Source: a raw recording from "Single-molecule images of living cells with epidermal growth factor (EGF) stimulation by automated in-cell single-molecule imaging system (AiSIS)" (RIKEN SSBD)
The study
An automated microscope found, focused and filmed living, serum-starved CHO-K1 (Chinese hamster ovary) cells expressing human EGFR-GFP, while a robot added EGF or mock solution (details from the group's paper on the system). The collection has one short movie per well from the inner 60 wells of a 96-well plate; 33 are available. There is no plate map, and wells are not known to be replicates.

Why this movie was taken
It is one field in this automated series, not chosen for what it shows. Grey is EGFR-GFP in the basal plasma membrane by TIRF, 488 nm (label and optics inferred). A spot can be one receptor, a cluster or unresolved neighbours. 100 consecutive frames, 33 ms apart, 0 to 3.3 s; 512 x 512 pixels, 0.072 µm per pixel, 37 µm across. EGF dose or mock, and time since addition, are unknown; no addition is recorded during the movie. Already scaled to 8 bits, so brightness cannot be compared between movies and bright spots may be clipped; lightly smoothed, fixed contrast, no time binning or photobleaching correction.

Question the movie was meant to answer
How are EGFR-GFP spots distributed on the basal membrane, and how do their positions and brightness behave over 3.3 s?

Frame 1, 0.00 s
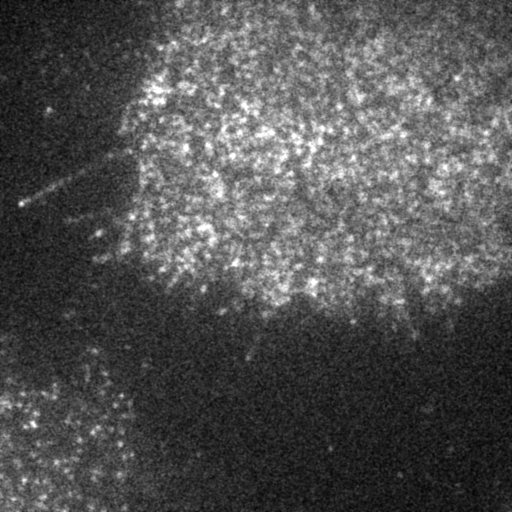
EGFR is a single-pass receptor in the plasma membrane. Known biology is that EGF binding favours dimers and larger clusters, kinase activation and trans-phosphorylation, after which receptors slow down and many enter clathrin-coated pits. CHO cells have little or no EGFR of their own, so the human EGFR-GFP supplies nearly all of it here, and TIRF limits the view to receptors in or just above the membrane facing the glass. The movie probes how these receptors are arranged and how far they move or change brightness over 3.3 s, too short to follow a full endocytic cycle.

Two cells with very different receptor densities share the field. The larger one carries so much EGFR-GFP that its spots merge into a mottled sheet, where bright patches may be clusters, pits, chance neighbours or membrane closer to the glass. Its neighbour has sparser, separable spots, probably from lower expression, although looser adhesion could contribute. The large cell extends thin processes, filopodia or retraction fibres; the longest, about 9 µm, carries receptor along its shaft and a bright spot at its tip. A few spots lie beyond the cell edges, perhaps on faint processes or membrane remnants. One frame cannot show mobility, and clustering alone does not reveal whether EGF is present.

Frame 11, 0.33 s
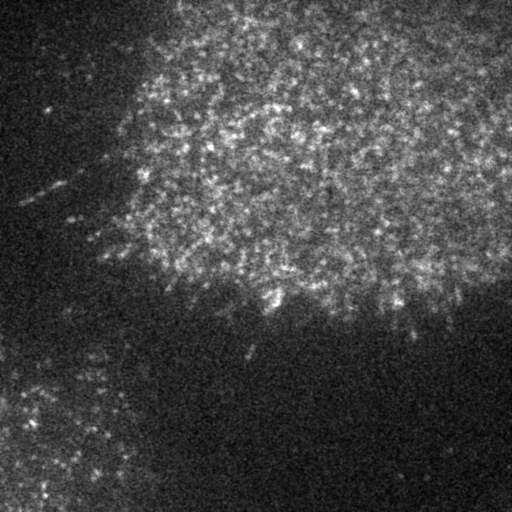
Most EGFR-GFP in the large cell is mobile. Its cell outline holds, yet the fine mottle inside is largely redrawn within a third of a second. In other CHO cells, EGFR-eGFP diffuses at about 0.1 µm²/s (PMC6650801); that would carry a receptor about 0.4 µm in this time, enough to reshuffle crowded, diffraction-limited spots without any membrane flow or trafficking. A minority stays put: two neighbouring bright spots inside the large cell's margin persist throughout, as does a bright spot in the sparse cell. These receptors are probably confined, perhaps in clusters, pits or cytoskeleton-bounded domains.

On the longest process, the tip spot seen at the start loses more than half its brightness within about 0.1 s while brighter stretches shift along the shaft. Receptor signal on the half nearer the cell disappears by about 0.2 s, leaving only the outer 4-5 µm visible. Receptors sliding away, the loss of a few fluorophores or the shaft rising from the glass could each explain this. The large cell dims by nearly a fifth, probably from bleaching, and nothing here shows whether EGF is present.

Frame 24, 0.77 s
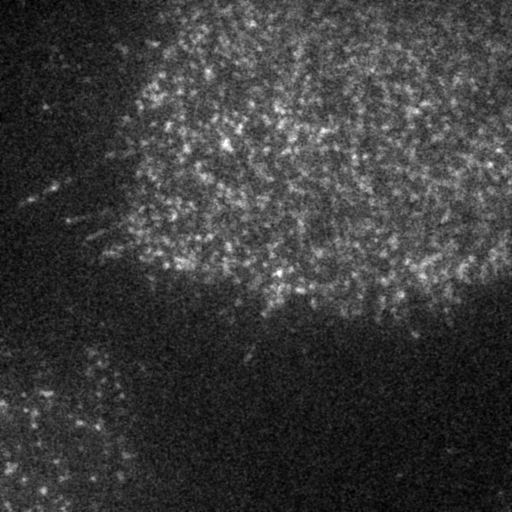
EGFR-GFP keeps redistributing along the membrane while both cells hold their shape. On the large cell's longest process, the tip partly brightens again by about 0.5 s, then the signal breaks into separate spots along the shaft by 0.77 s. This recovery weakens irreversible bleaching as the explanation for the earlier fade. The whole visible outer stretch brightens by roughly a quarter between about 0.3 and 0.7 s, so receptors sliding within it cannot be the only cause; the process moving closer to the glass, or receptors arriving from its unseen inner half, must contribute. At the lower margin, a seemingly isolated spot proves to sit on an attached process, because receptor signal bridges it to the cell at about 0.63-0.70 s.

Confinement looks temporary for some receptors. Of the two persistent spots inside the margin, one site remains occupied, but the other is empty by about 0.73 s. A brighter spot about 1 µm further inward appears by 0.47-0.53 s while the old one is still there, so it is made of other receptors and not the same cluster displaced. In the sparse cell, the earlier bright spot dims, perhaps by bleaching or receptor departure. Both cells' steady outlines and continued dimming reveal nothing about EGF.

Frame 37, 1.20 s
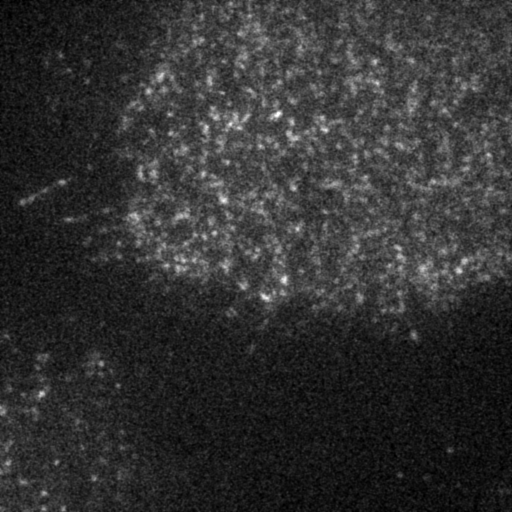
EGFR-GFP keeps exchanging between mobile and briefly held states, and both cells keep their outline. The brightest interior patch of the large cell holds its place and stays bright until about 0.97 s, then weakens gradually and is lost among its neighbours by about 1.2 s. So slow a decline fits receptors leaving or bleaching a few at a time, or chance neighbours drifting apart. It is too little evidence to call it endocytosis.

At the large cell's lower edge, receptors briefly form a bright curved patch near 1.13 s, which resolves into separate spots by 1.20 s. They probably crowd along a membrane fold or local barrier, then spread. On the longest process, the bright stretches keep shifting until receptor spans the shaft between two spots, consistent with one-dimensional sliding.

Confinement is easier to judge in the sparse cell. At least four spots there have kept their places since the movie began, 1.2 s in all, one of them with a scatter of only about 0.04 µm, while others are lost. Some receptors are thus essentially immobile for more than a second, with or without EGF. Overall signal dims further, so bleaching likely removes some spots.

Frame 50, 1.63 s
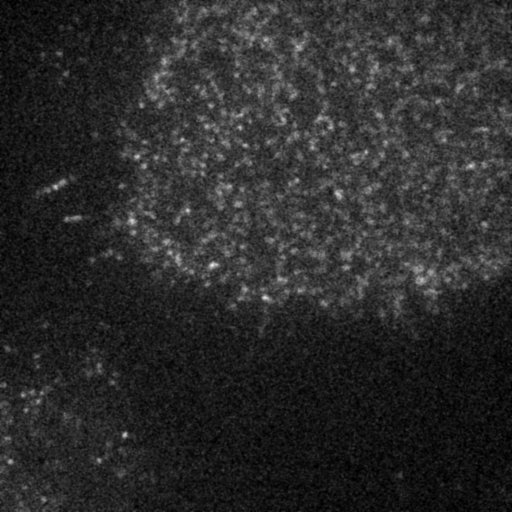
EGFR-GFP keeps passing through brief holds in a mostly mobile sheet, alongside a fixed minority. In the large cell's interior, one bright spot stays within about 0.2 µm from 1.20 to 1.40 s, fades by 1.50 s and is lost soon after; another, bright from 1.20 s, is gone by 1.33 s. Such short, unequal lifetimes suggest temporary trapping or chance overlap, with bleaching also ending some spots. Other receptors are held far longer. At the lower margin, receptors at the root of a thin process remain at one site throughout, where membrane curvature or underlying actin may slow them. In the sparse cell, several spots present since the start still keep place and brightness; one of these vanishes abruptly near 1.53 s, as bleaching of a single GFP, or perhaps a very few, would do.

On the longest process, the tip spot persists to about 1.33 s, then signal fades distally and gathers mid-shaft by 1.57-1.63 s. The total along the visible shaft falls only about as much as the surrounding membrane, so receptors sliding along the tube explain this better than the tip lifting from the glass. The neighbouring short process fills into a bar about 1 µm long. Neither outline changes, and EGF's presence remains undecidable.

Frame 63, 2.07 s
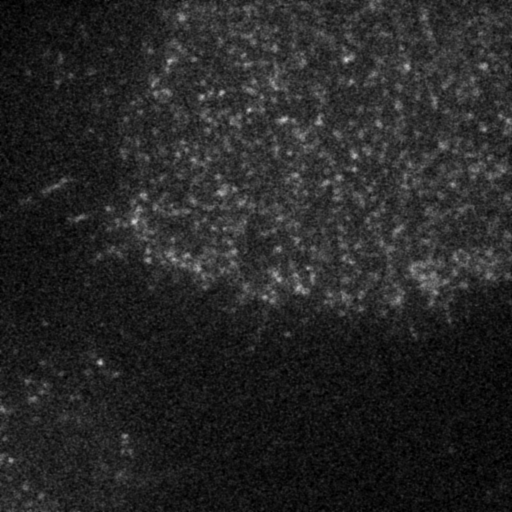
EGFR-GFP goes on mixing through most of the large cell, but a few sites hold receptor longer than the brief traps seen earlier. One interior patch stays occupied within about 0.2 µm from 1.63 to 2.07 s, and a second site brightens into a close pair by 2.00 s before one member weakens. Slowly moving receptors or repeated capture at a pit or actin-bounded domain could explain this; the frames cannot separate them. Other bright interior spots are lost by 1.70 s.

Receptors also line up along a thin track, visible at one place from about 1.83 to 2.00 s and broken up by 2.07 s. A membrane fold or underlying filament may guide them, though chance alignment is possible.

On the longest process, distal signal is back by about 1.73-1.77 s, although total shaft signal falls by a third near 1.7 s before partly recovering. Changes in height or exchange with the unseen inner shaft must therefore add to sliding. The short process's bar condenses to a spot by 1.87-1.93 s, then spreads again, consistent with sliding in both directions.

In the sparse cell, three spots held since the start disappear near 1.67, 1.77 and 2.03 s. Each is steady, then gone within about 0.1 s, which suggests immobile receptors reaching the bleaching of their last GFP. Another held site gains neighbouring spots.

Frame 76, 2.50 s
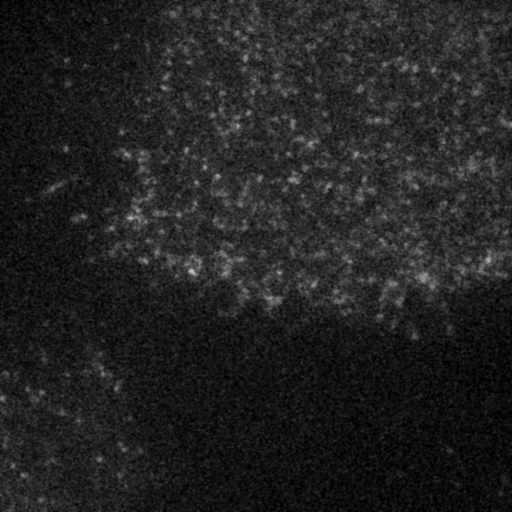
EGFR-GFP is still mostly mobile, but some of it lingers at particular places. Just inside the large cell's margin, receptor intermittently marks a straight track about 2-3 µm long, at nearly the same place from 2.07 to 2.50 s and roughly in line with the short process. A fold or actin bundle continuing into the cell could guide receptor there. Chance is not excluded, since rows of spots about as continuous occur elsewhere in this crowded cell with no process to match them. At the lower margin, the site by the root of a thin process stays occupied, gains receptor from about 2.13 s, peaks near 2.43 s, then spreads into a wider patch. The interior patch held in the last interval dims by about 2.13 s, while another interior site, where one member of the earlier pair lay, keeps its spot throughout.

On the longest process, signal gathers into a bright spot by 2.37 s, then becomes a dimmer bar. The total along the visible shaft falls by about a third from 2.37 to 2.50 s, so bleaching, lifting or departure adds to any sliding. In the sparse cell, the brightest spot holds until about 2.20 s before dimmer neighbours replace it. Separation or bleaching could explain that, and overall dimming continues. None of this distinguishes EGF from mock.

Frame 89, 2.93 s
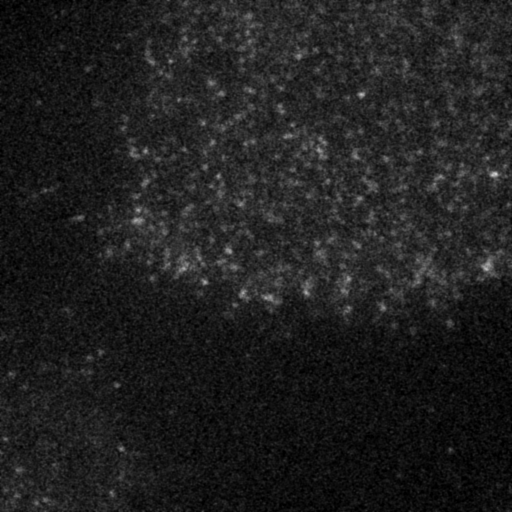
EGFR-GFP still exchanges rapidly across the large cell, while a few places hold or collect it. One interior site stays occupied, brightest at 2.57-2.63 s, then loosens into a group of dimmer spots by 2.93 s, as if receptors were partly released from a shared domain. Another interior site gains signal around 2.73 s, stays within about 0.2 µm and is brighter by 2.93 s. Receptor capture could explain this; so could a chance neighbour or membrane moving closer to the glass.

At least two lower-margin sites keep receptor throughout, supporting longer retention near the edge, though curvature, actin and adhesion geometry remain guesses. The straight track inside the margin is no longer distinct by 2.93 s, so any guidance there is intermittent. On the longest process, the signal shifts distally and fades, through sliding, bleaching or lifting.

The sparse cell retains two sites and loses others. A spot on the glass stays fixed, so stage drift is not causing this reshuffling. EGF's presence remains undecidable.

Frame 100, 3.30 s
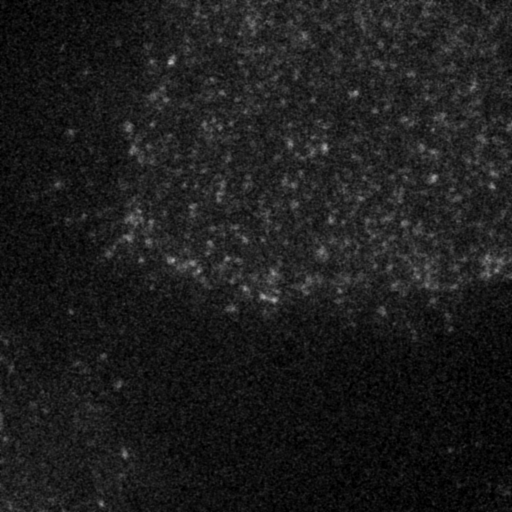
EGFR-GFP ends the movie as it began, mostly mobile, with certain places collecting and releasing receptor. Where the interior site had loosened into dimmer spots, a bright spot forms by 3.00 s, then spreads into a short bar by 3.17 s and separate spots by 3.30 s. The new spot lies about 0.8 µm from the earlier bright one, so receptors gather elsewhere within a loose patch about 1 µm wide. A broad membrane or actin domain could hold such a patch, but recapture at one pit is not supported and chance overlap remains possible. Near the large cell's lower-left margin, receptors similarly condense by 3.03-3.13 s and spread along the edge by 3.30 s, while another margin site stays occupied throughout. One isolated interior spot is quite different: it keeps place and brightness to the end, as an immobile receptor would.

On the longest process, distal signal returns by 3.13-3.17 s, then reappears nearer the cell, so the earlier fade was not final loss. The visible total nearly doubles from about 2.93 to 3.13 s, so the process approaching the glass or receptors entering from its unseen part must add to sliding. One held spot in the sparse cell brightens near 3.13 s, then dims.

Mobility, temporary holding and probable bleaching thus coexist within 3.3 s. Without a matched control, these cannot reveal whether EGF is bound.

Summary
EGFR-GFP diffuses in the basal membrane and pauses wherever something holds it. In other cells, single EGFRs switch among free, confined and immobile states lasting roughly 0.5-1 s, collect in clathrin-coated pits even without ligand, and stay confined or immobile about 30% longer after EGF (PMC4648588). Here a densely expressing cell and a sparser neighbour kept nearly fixed outlines while receptor redistributed within them. By 0.33 s most of the dense cell's mottle was redrawn. Many bright interior spots lasted a few tenths of a second, but others stayed much longer: spots in the sparse cell kept their places for 1.5-2 s, and one in the dense cell for at least the second half of the movie. Lower-margin sites were also occupied for long periods. On the longest process, the half nearer the cell went dark by about 0.2 s; receptor on the outer 4-5 µm kept shifting, with the tip dimming by 0.1 s and partly recovering by 0.5 s, and distal signal returning by about 1.75 and 3.13 s. A straight track inside the margin was marked intermittently from 2.07 to 2.50 s, though chance alignment remains possible. Both cells lost about 70% of their signal by 3.30 s, probably mainly by bleaching. The dense cell's spots consequently became easier to separate, so late sparseness need not mean internalisation or dispersal of clusters.

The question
The movie answers this partly. EGFR-GFP is distributed unevenly: crowded in one cell, sparse in the other, and present along thin processes (0.00 s). Most positions change within 0.33 s. Over roughly the first second, about three in ten detected spots in the sparse cell and one in eight in the dense cell still had a spot within about 0.2 µm after that time, beyond chance; crowding and bleaching make these rough figures. A small fixed minority persisted for more than a second. Spot brightness rises and falls locally, against a general decline clear from 0.00 to 3.30 s, but several fixed spots stayed steady and then vanished within about 0.1 s, at 1.53-2.03 s. The sparse cell and late frames show individual sites best; early crowding prevents reliable linking in the dense cell. Without intensity calibration and a matched control, diffusion rates, receptor number per spot and EGF's effect remain unanswered.

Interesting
1. Fixed spots in the sparse cell hold place and brightness, then disappear within about 0.1 s (1.53-2.03 s). This suggests immobile receptors carrying one or very few fluorescent GFPs, ended by bleaching, so true holding times are longer than seen. Confidence is moderate; detachment could also end them. Test by changing laser power, which should rescale the lifetimes if bleaching sets them, and with a clathrin marker, with and without EGF.

2. Receptor signal near the margins is better retained: about 40% remains within 1.5 µm of the edge at the end, against 25-30% in the central interior. Unbleached receptors may enter from the upper membrane, or the edge may retain receptor. However, the part of the cell at the edge of the field, far from any margin, retains as much, so uneven illumination probably contributes. Confidence in the pattern is moderate, in its cause low. Test by mapping the illumination, then bleaching the basal membrane and following recovery from edge to centre.

3. Visible receptor on the longest process rises as well as falls, nearly doubling from about 2.93 to 3.13 s, while its inner half stays mostly dark. Sliding redistributes receptor, as at 1.33-1.63 s, but height changes or supply through an inner shaft out of TIRF range must add to it. Confidence is moderate that sliding is not the whole cause. Test with a membrane dye and alternating TIRF and widefield views.

